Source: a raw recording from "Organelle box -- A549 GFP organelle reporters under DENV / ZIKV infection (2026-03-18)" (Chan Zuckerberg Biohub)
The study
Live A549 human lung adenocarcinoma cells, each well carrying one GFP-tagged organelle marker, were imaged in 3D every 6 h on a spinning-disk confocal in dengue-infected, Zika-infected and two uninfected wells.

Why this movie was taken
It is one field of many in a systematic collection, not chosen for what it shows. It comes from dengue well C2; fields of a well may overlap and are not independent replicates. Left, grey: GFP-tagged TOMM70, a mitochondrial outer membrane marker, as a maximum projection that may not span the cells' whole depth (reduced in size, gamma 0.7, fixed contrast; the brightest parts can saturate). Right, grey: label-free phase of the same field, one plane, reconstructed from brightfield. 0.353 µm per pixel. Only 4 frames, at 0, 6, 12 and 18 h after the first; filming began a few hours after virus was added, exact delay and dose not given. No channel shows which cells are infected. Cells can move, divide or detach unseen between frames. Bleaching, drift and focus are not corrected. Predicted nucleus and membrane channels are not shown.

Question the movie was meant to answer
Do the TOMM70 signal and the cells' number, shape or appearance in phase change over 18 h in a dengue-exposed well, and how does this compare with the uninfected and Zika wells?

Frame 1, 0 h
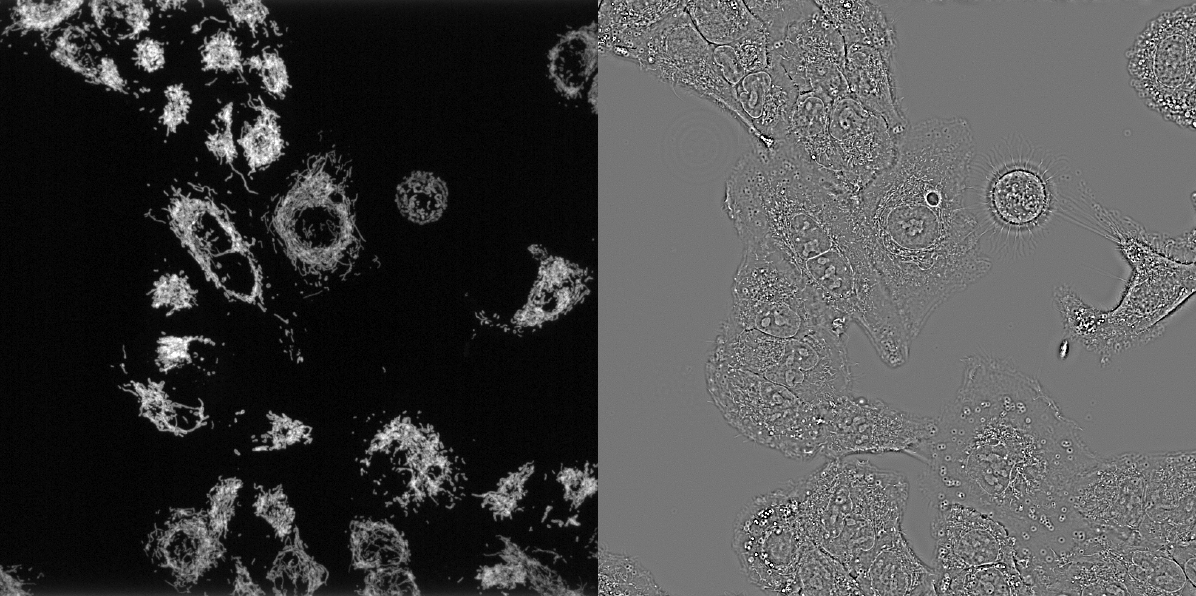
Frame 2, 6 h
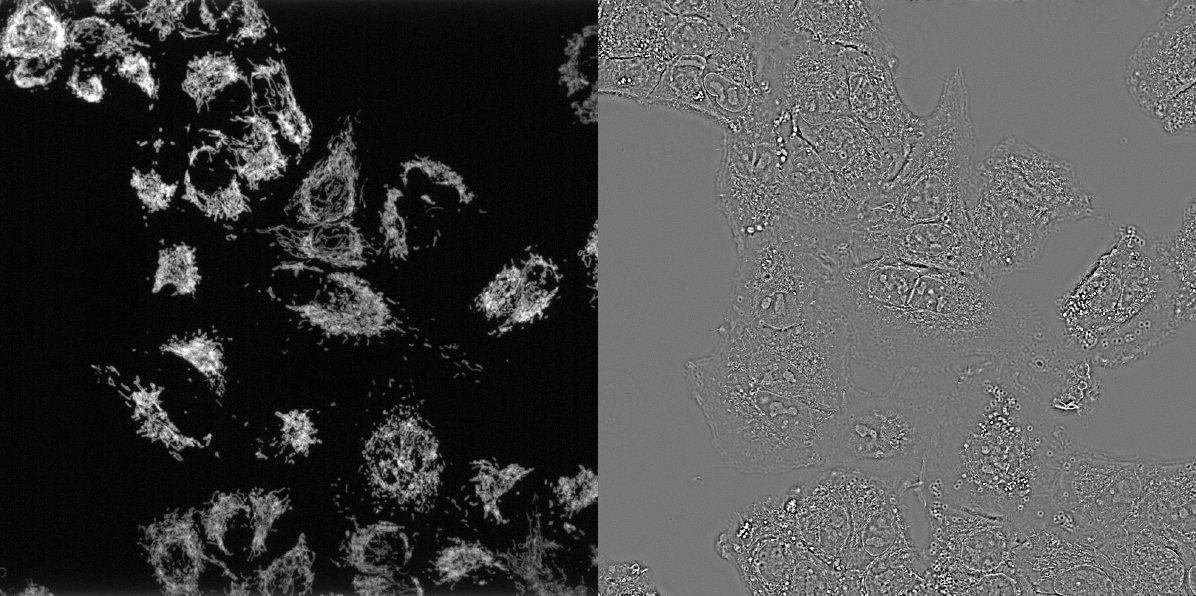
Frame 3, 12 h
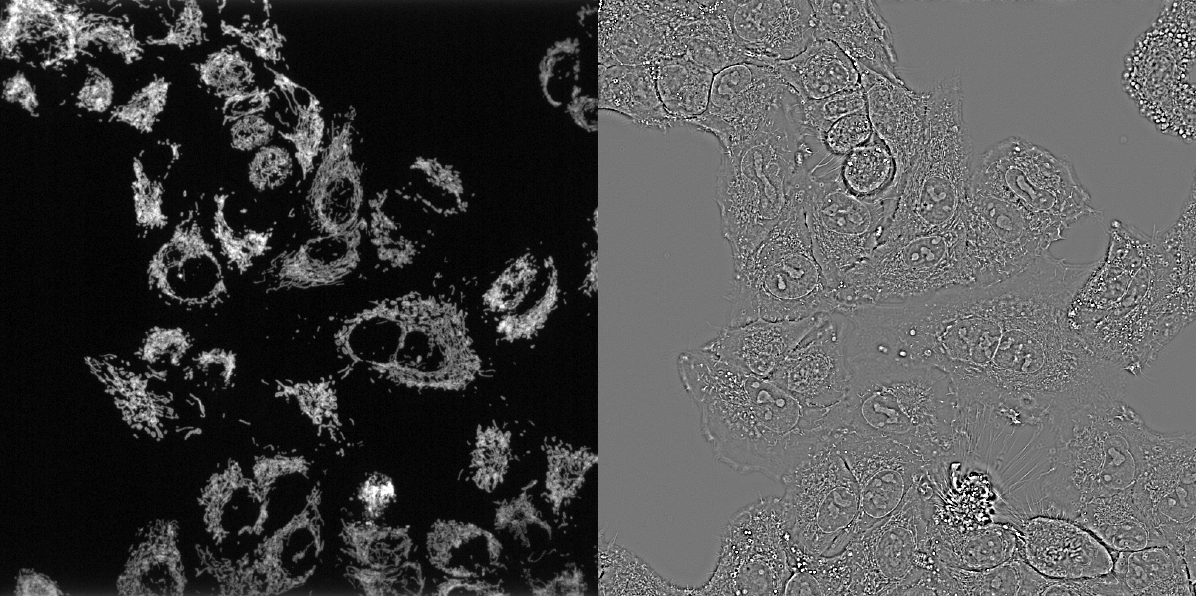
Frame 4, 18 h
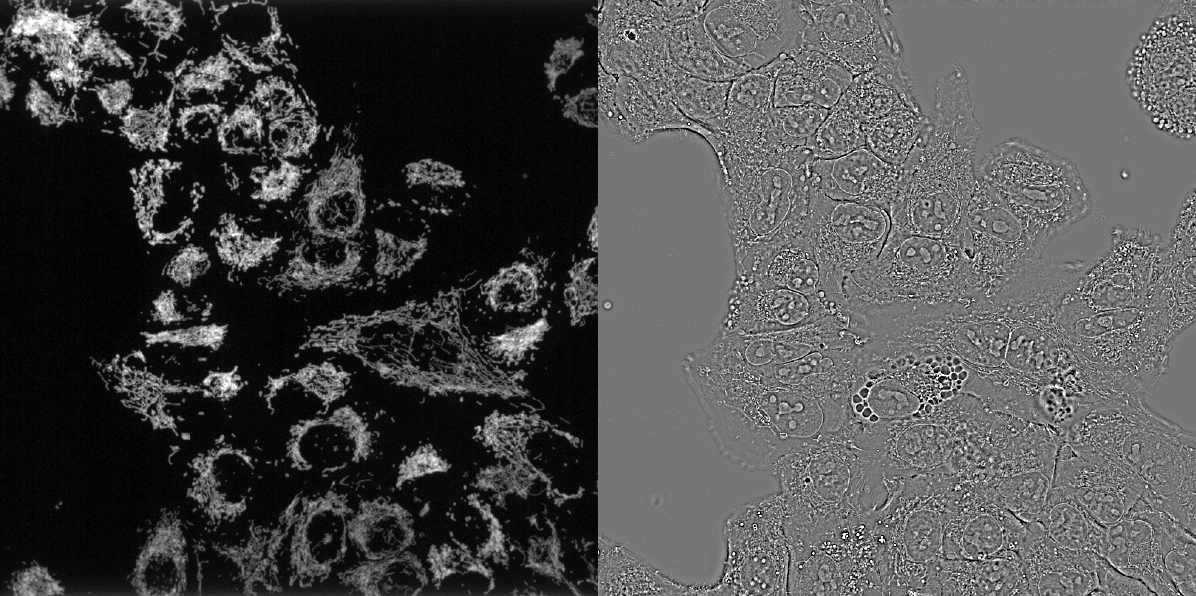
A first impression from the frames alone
A traceable cell fills with clear vacuoles while its TOMM70 network stays in place and tubular. Frames: a cell at nearly the same place in all four frames keeps a small one-sided mitochondrial patch. It is finely granular until 12 h, and by 18 h it is packed with round, clear, sharply bordered vacuoles around the nucleus. The cell stays spread, its TOMM70 signal is not lost and the tubules do not break into dots. Established: massive clear vacuoles can come from ER (paraptosis-like), macropinosomes or endosomes (methuosis-like), or lysosomes, and vacuolating death has been reported for Zika-infected cells. Inference: the swelling compartment is probably not mitochondrial, so vacuolation may precede or bypass mitochondrial failure. Infection status is unknown and this is one cell.

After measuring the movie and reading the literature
One cell fills with clear bubbles, mitochondria spared
One lung-cancer cell, the only one found in six filmed fields, filled with clear bubbles between two frames six hours apart while its mitochondria stayed thread-like; it sat in a dengue-exposed dish, but whether the virus caused it is untested.

What is missing comes first. Nothing in this film marks the vacuole membrane, infection, or mitochondrial function, and there is no frame between 12 and 18 h. Cause and mechanism are therefore untested.

What is seen is one cell in six fields. At 12 h it is flat and finely granular, with a mitochondrial patch on one side of its nucleus. At 18 h its perinuclear cytoplasm is a honeycomb of dark-cored, sharply rimmed vacuoles, 14 to 26 by strictness, with cores of 1.4-3.0 µm. Nucleus position and bent nucleolus match between 12 and 18 h; identity at 0 h is only probable.

The TOMM70 network stays tubular. Between 12 and 18 h mean object size rises from 78 to 152 px and integrated signal does not fall. Against this, object size was 307 px at 0 h, and the largest connected fraction fell from 0.98 to 0.88, mostly before the vacuoles appeared. The patch is also drawn into arms between vacuoles, so it is not simply in place. Slight dimming follows the whole field.

Nine of 26 vacuoles have almost no TOMM70 beside them, but eight have it around half or more of their rim. A non-mitochondrial compartment is the best reading. Watery content is inferred from dark cores in one plane. Projection cannot have created the vacuoles, which are seen in phase. It could create apparent TOMM70 contact, by summing depth, or hide a lining lying outside the projected depth or too dim to show. Phase reconstruction can invert contrast out of focus, which affects the watery-versus-lipid reading.

No comparable spread cell appears in five other movies: one dengue, two uninfected, two Zika. The detector recovers implants of this cell at half contrast, but was tuned on the same cell. Isolated dark round bodies appear in an uninfected field, and dark-spotted, probably dead bodies in the other dengue field and a Zika field. These speak against a specific dengue effect, which I put at 30%. Nor does the film show vacuolation preceding mitochondrial failure: this cell is not seen to die.

The record has no results and no paper was found. The nearest opened paper, a review, already says dengue virus induces vacuoles presumably from the ER, and that vacuolation can be spontaneous. Zika gives ER-derived vacuolation, and dengue impairs mitochondrial fusion in A549. What remains new is one cell seen before and after with a tubular TOMM70 network. The deciding work is a blind count over all fields, then the VPS35 and RAB11A reporters with an infection stain.

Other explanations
What swells (sums to 100%): endosome, macropinosome or lysosome about 50%. For: large packed clear vacuoles with spared mitochondria; A549 can make macropinosome vacuoles under a drug. Against: no tracer or marker.
ER dilation, paraptosis-like, about 30%. For: published ER-type vacuolation with flaviviruses. Against: paraptosis usually also swells mitochondria (abstracts), not seen here.
Lipid droplets about 10%. For: round, packed, one plane. Against: dark cores, while droplet-like granules are bright.
Swollen mitochondria about 8%. For: 8 of 26 rings touch TOMM70 over half or more. Against: no TOMM70 rings, tubules intact.
Imaging artefact about 2%. Against: confined to one cell with sharp neighbours.
Cause (a separate question): sporadic stress, neighbouring dead cell or local condition about 70%. For: 1 cell only; isolated vacuoles in an uninfected field. Against: 0 of 2 uninfected fields has a packed cell, too few to decide. Dengue about 30%.
Cell replacement between 12 and 18 h: about 7%. Against: nucleus position and nucleolus match.

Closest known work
Nearest opened: PMC5342458, review: dengue and West Nile viruses induce vacuoles presumably from the ER, mechanism unknown; vacuolation can also be spontaneous. Same: vacuolation with dengue. What is left as new: only one living cell seen before and after, with a tubular TOMM70 network.
PMC7508361 (opened): Zika-infected myoblasts, paraptosis-like vacuolation by EM at 48 h; other virus and cell.
PMC6971992 (opened): review describing Monel et al. 2017 (PMC5470047, not openable): time-lapse and EM of ER-derived vacuoles in Zika-infected cells. I could not check whether Monel et al. show mitochondria.
PMC7697661 (opened): vacuoles in Zika-infected neural progenitors.
PMC8121593 (opened): dengue raises vacuolated monocytes, 82.5% against 24.1% at 24 h; other cells, mitochondria not in passages read.
PMC4696832 (opened): dengue impairs mitochondrial fusion in A549 at 24 h, moi 10; same cell line, no vacuoles in passages read.
PMC9267113 (opened): Jaspine B gives macropinosome vacuoles in A549; drug.
PMC6169148 (abstract only): phase-lucent macropinosomes not overlapping mitoTracker; drug, colorectal cells.

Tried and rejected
Swollen mitochondria: made unlikely, not excluded (9 of 26 rings without TOMM70, 8 of 26 with half or more). Fragmentation at vacuolation: not supported, size rose from 78 to 152 px between 12 and 18 h, though it was 307 px at 0 h. TOMM70 loss: integrated signal rose, mean dimmed with the field. Recurrence: none in 5 movies. Strict detector: 8 against at most 2 elsewhere. Phase drift estimates were unreliable and discarded. Monel et al. could not be opened and the last search was refused, so the dengue vacuolation literature is not exhausted.

